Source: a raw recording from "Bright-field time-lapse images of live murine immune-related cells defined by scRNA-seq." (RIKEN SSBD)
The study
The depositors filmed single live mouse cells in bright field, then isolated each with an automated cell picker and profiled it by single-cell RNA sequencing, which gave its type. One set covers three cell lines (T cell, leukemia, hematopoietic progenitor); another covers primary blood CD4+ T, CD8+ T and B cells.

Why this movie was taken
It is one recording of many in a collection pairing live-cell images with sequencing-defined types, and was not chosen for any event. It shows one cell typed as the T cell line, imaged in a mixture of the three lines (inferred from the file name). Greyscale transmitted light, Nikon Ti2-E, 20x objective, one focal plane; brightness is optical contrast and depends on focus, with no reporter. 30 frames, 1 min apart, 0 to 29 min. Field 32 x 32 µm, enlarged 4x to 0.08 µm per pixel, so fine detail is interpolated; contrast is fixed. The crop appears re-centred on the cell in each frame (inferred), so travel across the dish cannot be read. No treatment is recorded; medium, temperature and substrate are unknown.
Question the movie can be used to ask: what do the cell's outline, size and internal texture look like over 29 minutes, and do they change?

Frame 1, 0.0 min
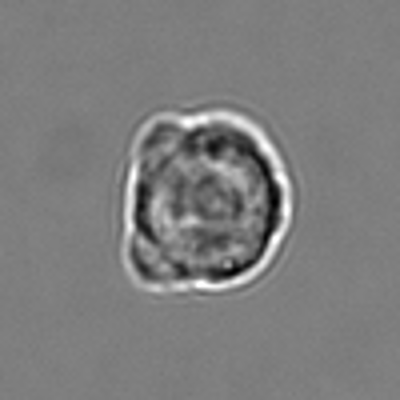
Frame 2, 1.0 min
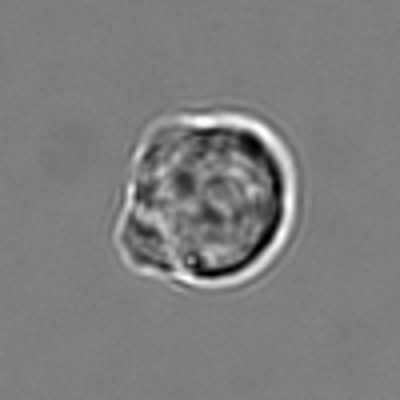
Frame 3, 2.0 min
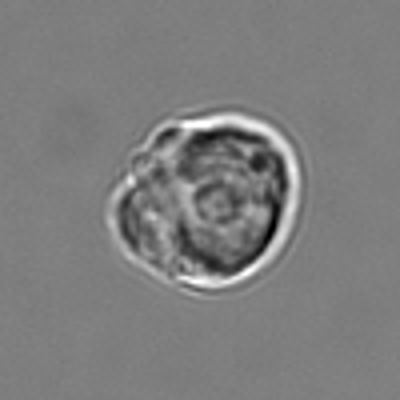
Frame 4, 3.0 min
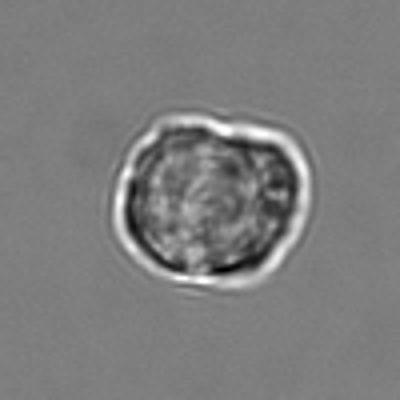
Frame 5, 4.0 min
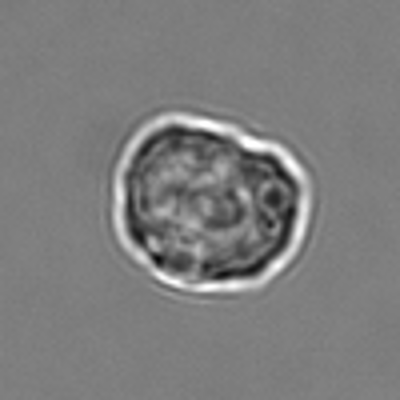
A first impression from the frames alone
Protruding side switches within one minute while interior landmarks seem to stay put. At 2 min the cell has a rounded, sharply bounded body and a wide granular lobe. At 3 min that side is a smooth arc and a cap bulges from the opposite side. A half-turn or roll could mimic this. However, the compact dark body at 2 min already lies on the future cap side, and dark granules sit about 2 µm along that same margin at 3 min. The central ring, though fainter, also stays in roughly the same place. If these are the same structures, the cell truly swapped its yielding side instead of turning over. That would mean cortical tension and cytoplasm were redistributed across a whole cell about 15 µm wide in under 60 s, as in a cortical oscillation.

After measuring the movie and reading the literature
A T cell's bulge appears to swap sides
In one mouse T cell a bulge seemed to jump to the opposite side within a minute, once, but measured against faint background marks the cell more probably moved into the lobe it already had, so the claimed swap is not supported.

What could not be tested comes first. There is one event in one cell, one focal plane and one frame a minute. Stage error was not measured in the same session, and no marker reports myosin, tension or the nucleus. Cause and mechanism are therefore untested.

The change of shape is real. At 2 min this T-line cell carries a broad granular lobe on its left; a minute later that side is smooth and a shoulder stands on the right. The strongest bulge moves from 195 to 27 degrees in the crop, in 1 of 29 steps examined here, and the outline changes more than at any other step of the movie. The background is continuous, so no frame was spliced.

That interior landmarks stayed put is not established. The unrotated interior match is the movie's lowest, 0.16, and the best over rotation, 0.40, lies within the range for unrelated cells, 0.28-0.41. This does not show that they moved, because the measure is weak in motile cells generally. By eye, one dark body may persist within about 1 um after background alignment, which favours the first reader. A half-turn in the plane has no support; a roll out of the plane remains possible.

The excerpting of the data could have produced the apparent switch, because the crop is re-centred on the cell. Background marks shift by 2.15 um between the two frames. Against them the right rim retreats 1.16 um and the lobed left side advances 1.60 um, with 31.4 um2 gained on the left and 0.4 on the right. The simplest reading is that the cell moved into its existing lobe and left a shoulder behind.

Several measurements weaken this. Such shifts are common (up to 2.64 um in this movie, 3.62 um in another) and tend to reverse, as jitter would. A round T cell from another plate reaches 1.32 um in 1 of 29 steps, though never more than 8 pixels sideways against 24 here. If more than about half of the shift were stage error, the right rim would be static or advancing. The movement reverses two minutes later, and the halo evidence is faint in frame 4. I therefore put this reading at about 60%.

Large jumps of the bulge occur in 9, 16 and 12 of 29 steps in the three motile T cells scored, near the third expected by chance. Rim advance against the background was measured only in this cell.

The record reports nothing of this, and no paper was found. The nearest opened paper, PMC2808253, describes nocodazole-treated T cells moving by sequential blebs with cytoplasm flowing into them and frequent turning. What remains is one apparently untreated case of a known kind; whole-cell tension reversal is unsupported.

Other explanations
1. Partial roll or out-of-plane turn, alone or contributing (about 20%). For: interior pattern poorly matched; +12 deg fits better than 0 with the rim included (0.46 against 0.31). Against: no support for an in-plane half-turn; the mirrored match (0.43) is slightly below the direct one (0.46), a difference too small to decide.
2. Left lobe retracts and a separate bulge grows on the right (about 15%). For: it is what the crop shows; large jumps are frequent; it holds if more than about half of the shift is stage error. Against: no right-side advance in the background frame.
3. True cortical oscillation or whole-cell tension reversal (about 3%). For: the direction change is real in the crop, and one dark landmark may persist. Against: no cap advance against the background; jump counts near chance; no periodicity shown. Not testable at 1-min sampling.
4. Spliced frame or focus change (about 2%). Against: background texture continuous at all 29 steps (r 0.74-0.84); halo stays sharp.

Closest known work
Nearest opened: PMC2808253 (passages). Nocodazole-treated CCRF-CEM T cells and human T-lymphoblasts extend sequential blebs, move progressively with cytoplasm flowing towards the blebbing area, and turn often. Same: T-lineage cell apparently moving into a lobe. Differs: drug, human cells, faster imaging; our lobe is not proven to be a bleb. PMC7028084 (passages): Arp3-knockdown mouse T cells show blebbing migration with transient balloon-like protrusions; knockdown, fluorescence. PMC5010735 (passages): zebrafish progenitors alternate runs with bleb-rich tumbles and reorient. PMC2705188 (passages): unattached cells contract on microtubule depletion. Bornens 1989 (lymphoblast cortical oscillation) and Paluch 2005 (shape oscillation) were seen only in reference lists, not opened: leads only. PMC4328143: abstract only. Left as new: only that one apparently untreated mouse T-line cell (no treatment recorded) shows such a step in bright field; no new mechanism.

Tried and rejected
Rotation registration of the interior: indecisive (3-4 best 0.40 against 0.28-0.41 for unrelated cells), although it finds clear matches in quiet steps (0.66 for frames 10-11). Planned synthetic half-turn control was not run. LoG tracking missed the visible dark body. First background-spot search hit its window limit in frames 4-5 and was replaced. Solidity insensitive (0.98-0.99). Same-session stage control and background-frame rims in the other motile cells: not run. Searches 36 and 38 refused.

